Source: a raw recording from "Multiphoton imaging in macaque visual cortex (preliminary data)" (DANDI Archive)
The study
Visual cortex (V1/V2) of pig-tailed macaques was labelled by viral vector with the calcium indicator GCaMP6s and imaged in the living animal by two- or three-photon microscopy. Gratings of varied direction and spatial frequency were shown to measure visual responses at several cortical depths.

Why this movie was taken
It is one recording of that collection, not chosen for what it shows, so it may be uneventful. Male macaque 134, 4 years old, AAV(PHP.eB)-CAG-GCaMP6s; one plane 400 µm deep, three-photon excitation at 1300 nm. One grey panel: GCaMP6s fluorescence, brighter as calcium rises in active cells and their processes; fine flickering grain is imaging noise. Throughout, a grating is shown for 2 s about every 3.3 s (12 directions, 6 spatial frequencies), but the onset and identity of each are unknown. The clip is a 59 s excerpt of a longer recording, 201 frames; two raw frames averaged per frame, then a running mean of 3 frames and 1.8 px smoothing, so fast changes are blurred. The clock is estimated. No motion or bleaching correction; fixed contrast, gamma 0.8. Scale not recorded; the picture may be rotated or mirrored.

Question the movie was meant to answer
Does fluorescence in labelled cells at this depth change during grating presentation, and if so, where, when and how strongly?

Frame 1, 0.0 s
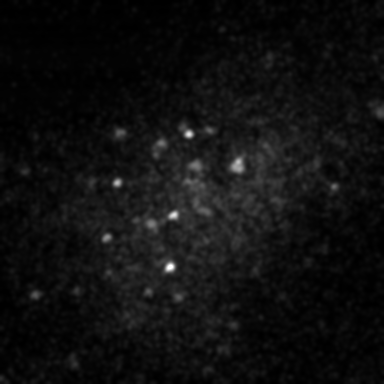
This is a thin optical plane through living macaque visual cortex, and at 400 µm it probably lies in layer 2/3. There, pyramidal cells and local inhibitory neurons receive visual input relayed from the thalamus through deeper layers and exchange signals through dense neuropil. Many neurons in V1 and V2 are known to prefer particular grating orientations, directions and spatial frequencies. When such a cell spikes, calcium enters through voltage-gated channels and binds GCaMP6s, which brightens over a few hundred milliseconds and fades over a second or more. Repeated gratings therefore test which cells are driven, though each should respond to only some of them. The CAG promoter is not neuron-specific, so some labelled cells could be glia.

Labelling is sparse at this moment: about twenty compact bodies stand out from a faint haze, probably fine axons and dendrites, that is strongest centrally, where excitation or expression may be better. Several small round profiles are very bright, while a larger, roughly triangular profile resembles a pyramidal soma. The small ones could be somata, or thick dendrites cut across. One frame cannot separate high calcium from heavy indicator expression, so brightness here is only a baseline; activity must show as change within a cell.

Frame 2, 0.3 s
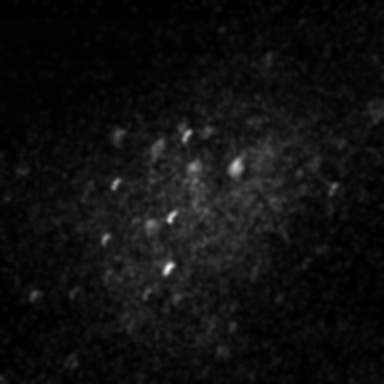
The cortex itself is moving here, and the large soma may just be starting to brighten. The small bright profiles all stretch into short, similarly curved streaks within 0.3 s, and the larger soma is displaced and smeared the same way. Neurons do not change shape together this quickly, so the tissue has shifted as a block while successive frames were averaged. In living brain, heartbeat, breathing or small body movements commonly push cortex by a few micrometres, and one of these is probably responsible, though the frames cannot say which.

The shared path suggests that the small profiles are fixed in the same tissue as the somata. Several look dimmer, but their light summed along the streak is unchanged, so this is smearing and not falling calcium. The large soma's summed light instead gains about 10%. That would fit calcium beginning to enter as the cell spikes, but it is barely above the noise. A faint elongated profile near the centre is no longer distinct; a slight shift in depth or noise could explain that as well as fading activity. Any grating response must outlast such shifts.

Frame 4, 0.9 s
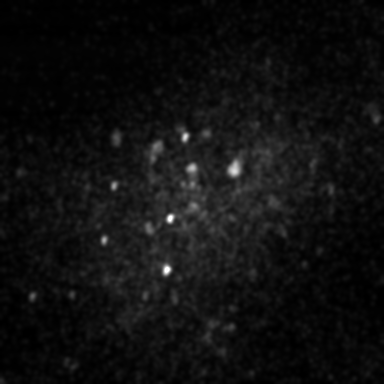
The large, roughly triangular soma is brightening, most simply because it is spiking and calcium is binding GCaMP6s. Movement has nearly paused: by 0.6 s the small streaks have condensed into compact spots, which barely drift by 0.9 s. Allowing for the shift, the large soma's signal above the local haze rises by about 17% between 0.3 and 0.9 s, continuing the smaller gain before it. The central soma beside it gains about a quarter as it sharpens, and the diffuse patch below that roughly doubles.

These gains are not a general brightening. Most of the small bright profiles recover their peaks only because their light is gathered into a smaller area, and their totals stay within about 10%. The soft, round soma beside the bright central spot goes the other way, becoming narrower and about a quarter fainter, and one small profile at the side of the group also dims. A slightly different depth of section could produce such losses, and could contribute to the gains. The smooth rise over about a second suits a train of spikes, but nothing here says whether a grating drove it.

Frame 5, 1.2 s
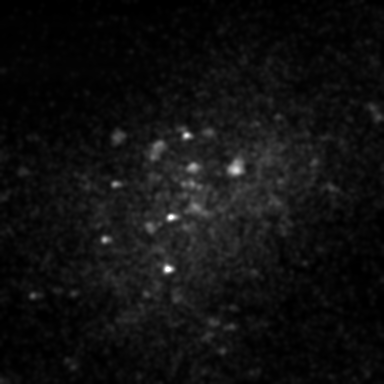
Calcium activity now appears to be spreading through the neuropil: the haze of fine processes brightens by about a tenth between 0.6 and 1.2 s, most of all around the central cells. The diffuse central patch gains about a third in the last 0.3 s, and the soma at the group's upper edge and the elongated profile near it gain 10–20%. The large soma has stopped rising and holds close to its highest level. A common rise in processes and several somata, with different cells leading and following, is what a shared volley of synaptic input and spikes should produce.

The tissue is also shifting again. The small bright profiles all move slightly the same way and gain a short tail on the same side, which lowers their peaks. That movement, probably heartbeat or breathing, smears the large soma and the patch too, but smearing only redistributes light, so it cannot add signal to the patch or the haze. A depth shift could change individual somata, yet it is a poor explanation for a brighter haze across the whole labelled area. Grating onset is unknown, so spontaneous activity remains possible.

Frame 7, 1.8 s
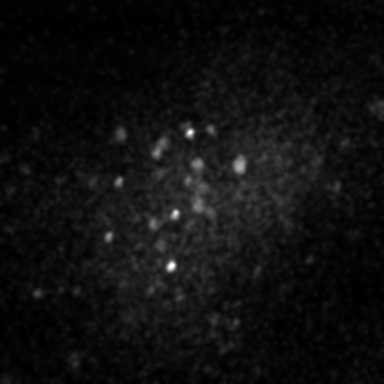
The first bout of calcium activity is ending, and its cells do not fall together. From 1.2 to 1.8 s the large soma loses about a fifth of its signal above the haze, and the neuropil dims by about 8%. The diffuse central patch instead keeps rising until 1.5 s and has only begun to fall, while the upper-edge soma and elongated profile peak between 1.2 and 1.5 s. GCaMP6s normally takes a second or more to fade after spiking, so this early, staggered decline suggests that the cells stopped firing at slightly different times.

The cortex moves through the same interval. Midway, the small bright profiles take on the same hooked outline, and by 1.8 s each is compact again but displaced. Their peaks therefore recover just as the large soma dims, so smearing does not explain its loss.

The large soma now looks oval, and its triangular outline is weaker evidence for a pyramidal cell than it first seemed. The elongated profile resolves into two lobes, perhaps two neighbouring cells or a soma with its dendrite. A faint patch above the lowest bright profile could be noise or a slight depth change.

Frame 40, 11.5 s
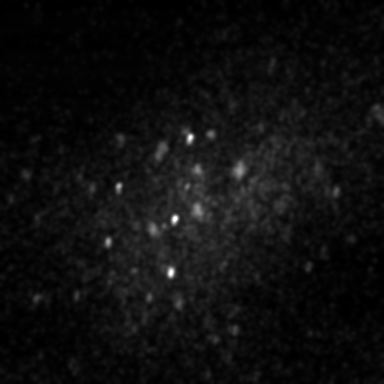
The neuropil and several somata have just gone through a second calcium transient. After the first bout the haze reached a steady floor by about 2.4 s and stayed there until about 9 s. It then brightened by roughly a third, rising over about 1 s to a peak at 10.6 s and losing half of that gain within 0.7 s. The somata followed it: above the local haze, the large soma gained about 45% by 10.6 s, the soft soma about two thirds by 10.9 s, the diffuse central patch nearly tripled, and the two-lobed profile and the upper-edge soma rose as well. By 11.5 s the large soma is back near its starting level, while the central patch is still high.

The small bright profiles show no common rise, so neither the laser nor a brighter plane explains this. Calcium entering through spikes and synaptic input does. The soma beside the large one dims instead.

The quiet stretch lasted about two grating cycles, apart from smaller rises in the soft soma and central patch near 7–8 s. Most of this population therefore did not answer every grating, as expected of tuned cells, though the transient could also be spontaneous. The cortex keeps rocking with a period just under 2 s, which suits breathing.

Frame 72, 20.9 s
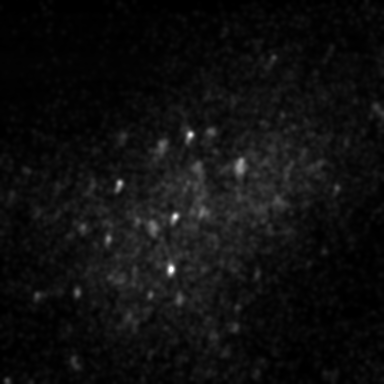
Another calcium transient has just peaked, and this one is concentrated in a different part of the tissue. After a quiet stretch, and a small rise in the haze at about 17 s, the neuropil brightens by a quarter from 18.6 s to a peak near 19.8 s. The gain is about 45% between the soft soma and the tissue's lower edge, but only about 10% around the large soma. The soft soma joins strongly, to more than three times its level before the rise at 20.4 s, and the upper-edge soma roughly doubles. The large soma gains only modestly, and the diffuse central patch, so active at 10.9 s, stays silent. Different neurons are being recruited, as gratings of different orientation or spatial frequency should do; GCaMP imaging in macaque V1 has shown orientation responses organized in columns [PMC4956408]. The stimulus identity is unknown, so this remains an inference.

The soma beside the large one behaves differently. It sinks to about half its 11.5 s level near 16 s, recovers at 19.8 s and is faint and ill-defined again at 20.9 s. Two bright profiles weaken over the same interval while the small profile at the far side of the group strengthens, so slow tilt or depth drift is the likelier cause there. The breathing-like rocking continues.

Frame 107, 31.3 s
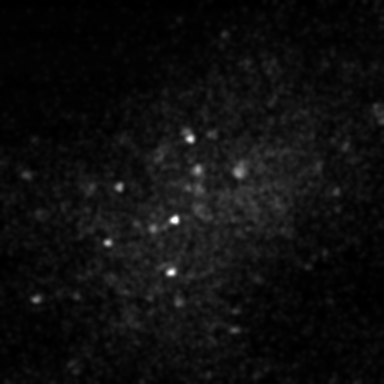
The tissue has been through one more calcium transient and then a long quiet spell. The haze, back near its floor by about 22 s, brightens again by a quarter at 24.2 s and returns by 25.4 s. The soft soma roughly doubles by 23.9 s, the large soma gains about 45% and the central patch about 70%, while the upper-edge soma barely changes. The mixture of participants differs from that at 20 s, which suggests another selection of driven cells. From 26 to 31 s the haze stays flat, so roughly one and a half grating cycles passed with little population response. The soft soma's small, dim appearance at 31.3 s is therefore mostly low calcium after its earlier activity.

Slower changes point to depth or tilt. During the quiet spell the bright central spot and the small bright profile to the side of the soft soma strengthen, the upper bright profile gains a companion lobe, and the small profile above weakens. The soma beside the large one also becomes compact and brightens at 30–31 s, without any rise in the haze or in the large soma. GCaMP6s could be reporting isolated spiking there, but its course follows those small profiles, so a plane nearer its centre is the better explanation. The breathing-like rocking continues.

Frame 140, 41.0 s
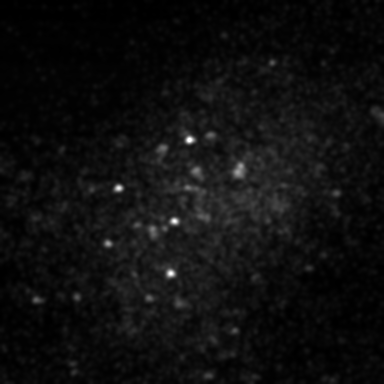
The cortex shows three weaker calcium rises here, the last about a second before 41.0 s. The haze gains about 10% near 33 s, mainly around the large soma, slightly less at 37–38 s, and almost 20% at 40.1 s, and it is back near its floor by 41.0 s. The soft soma brightens with the last rise, reaching roughly twice its level of a few seconds earlier at 39.8 s, so its broader, brighter form is best read as returning calcium. The large soma gains only modestly, and the central patch and upper-edge soma do not join.

The two-lobed profile also returns, but it recovers gradually over several seconds, as the small profile at the side of the group brightens and the bright central spot weakens. Calcium and a slow change of tilt or depth probably both contribute there. The same slow change explains why the upper bright profile has lost its companion lobe, and why the soma beside the large one is faint at 39.2 s and clearer by 41.0 s.

Below that soma, a thin transverse streak at 41.0 s lies where a row of small dots is visible at 40.4 s, so blurred dots are as likely as a neurite. No rise can be assigned to a grating.

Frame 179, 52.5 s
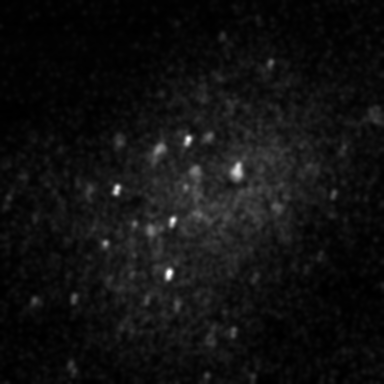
The large soma and the neuropil around it are in the strongest calcium transient of this interval. The haze sank to its lowest level near 45 s and showed only slight rises at 47 and 49 s. From about 51.3 s it climbs by roughly a third within a second, peaking at 52.2 s. Above that haze the large soma rises by about 80% from 50.7 to 52.2 s, regaining a broad base and narrow top that again suit a pyramidal cell. The two-lobed profile, the soft soma and the upper-edge soma brighten with it. The diffuse central patch stays silent.

The neuropil gain is about twice as large around the large soma as between the soft soma and the tissue's lower edge, the reverse of the transient near 20 s. A depth shift should also have changed the small bright profiles, but they show no common rise, and smearing as they double would dim the soma. Calcium entry during a burst of spikes and synaptic input is the better explanation. The soma beside the large one recovers too, though its brightness has varied with depth before.

A preferred grating could have driven this, but the stimulus timing is unknown and spontaneous activity is not excluded.

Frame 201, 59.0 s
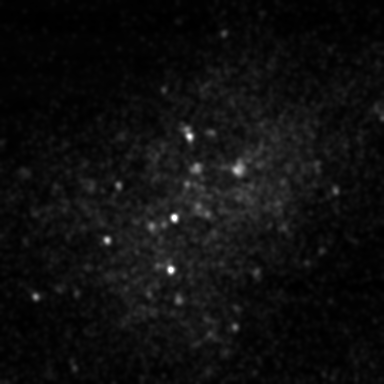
The large soma's calcium falls, rises again and falls once more, so it was driven a second time. It loses more than a third of its signal by 54.0 s as the haze fades almost to its floor. Both begin rising again at about 54.6 s, the soma regains its full height at 56.3 s, and by 57.8 s both are back near baseline. The brightness still seen at 57.2 s belongs to this second transient. The second rise starts about 3.3 s after the first, as two successive effective gratings would produce, but one interval is weak evidence.

The second volley resembles the first in the neuropil around the large soma, yet it recruits other cells too. The diffuse central patch, silent at 52 s, nearly triples by 56.9 s, and the soft soma more than doubles by 55.5 s. The two-lobed and upper-edge bodies rise again and then fade, most simply as their calcium is cleared.

Some changes are still those of a moving plane: the upper bright profile regains its companion lobe, and the soma beside the large one brightens toward 59.0 s without the haze. The small bright profiles end as bright on average as they began, so bleaching is slight. Breathing-like rocking continues. Repeated calcium transients are clear; their tie to gratings is not.

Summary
At 400 µm in macaque visual cortex, spikes and synaptic input admit calcium that brightens GCaMP6s. About twenty labelled bodies lie in faint haze, probably neuropil. The large soma is probably pyramidal; the small bright profiles could be somata or dendrites cut across.

The main biological event is a series of calcium transients shared by neuropil and several somata. The haze peaks near 1.2, 10.6, 19.8, 24.2, 40.1, 52.2 and 56.3 s, with smaller rises near 17 and 33 s. The strongest add about 30% over its quiet level, rising in about 1 s and half-decaying in 0.7–1.4 s. The large soma nearly doubles at about 1, 52.2 and 56.3 s; the soft soma is strongest at 10.9, 20.4 and 23.9 s; the central patch is strongest at 1.5, 10.9 and 56.9 s. The small bright profiles keep the same mean brightness during transients and quiet periods, which argues against laser changes, focus or bleaching as the cause.

Movement is superimposed. The tissue rocks every 1.95 s, probably with breathing, and drifts slowly in tilt or depth. The soma beside the large one mostly follows that drift.

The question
Fluorescence does change during the grating sequence, in the neuropil and in at least five bodies: the large soma, the soft soma, the two-lobed profile, the upper-edge soma and the central patch. These changes last 1–3 s, as GCaMP6s transients should. They involve different cells and regions each time: near 20 s the haze gains about 45% between the soft soma and the tissue's lower edge but 10% around the large soma, while at 52 s the larger gain is around the large soma. Such selection is what orientation or spatial-frequency tuning would give, and in mouse V1 neuropil responds to gratings more reliably than nearby somata [PMC5519560].

Whether gratings caused them is not established. The transients do not follow the 3.3 s cycle clearly enough to separate from chance, although a selective population need not respond to every grating, and spontaneous activity could look similar. Assigning responses and measuring tuning would need stimulus times, motion correction and repeated trials.

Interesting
1. Cells join different transients. The central patch is nearly silent at 20 and 52 s yet nearly triples at 56.9 s, when the large soma is active again. Different stimulus preferences are the likeliest reason, with moderate confidence. Aligning the stimulus log and averaging repeats would test it.

2. Rhythmic cortical movement. A very regular period of 1.95 s, about 31 per minute, suits breathing or a ventilator; three other recordings from this animal rock every 1.95–2.05 s. I am confident of the rhythm and moderately confident of the cause, since a faster heartbeat could be aliased. Recording breathing and ECG with faster scanning would test this.

3. Small profiles change slowly in opposite directions. The profile to the side of the soft soma brightens whenever its neighbour above dims, throughout the movie, and the upper bright profile's companion lobe tends to go with the first. Slow tilt or depth drift explains this better than calcium. A calcium-insensitive red label, or fast volumes, would separate the two.

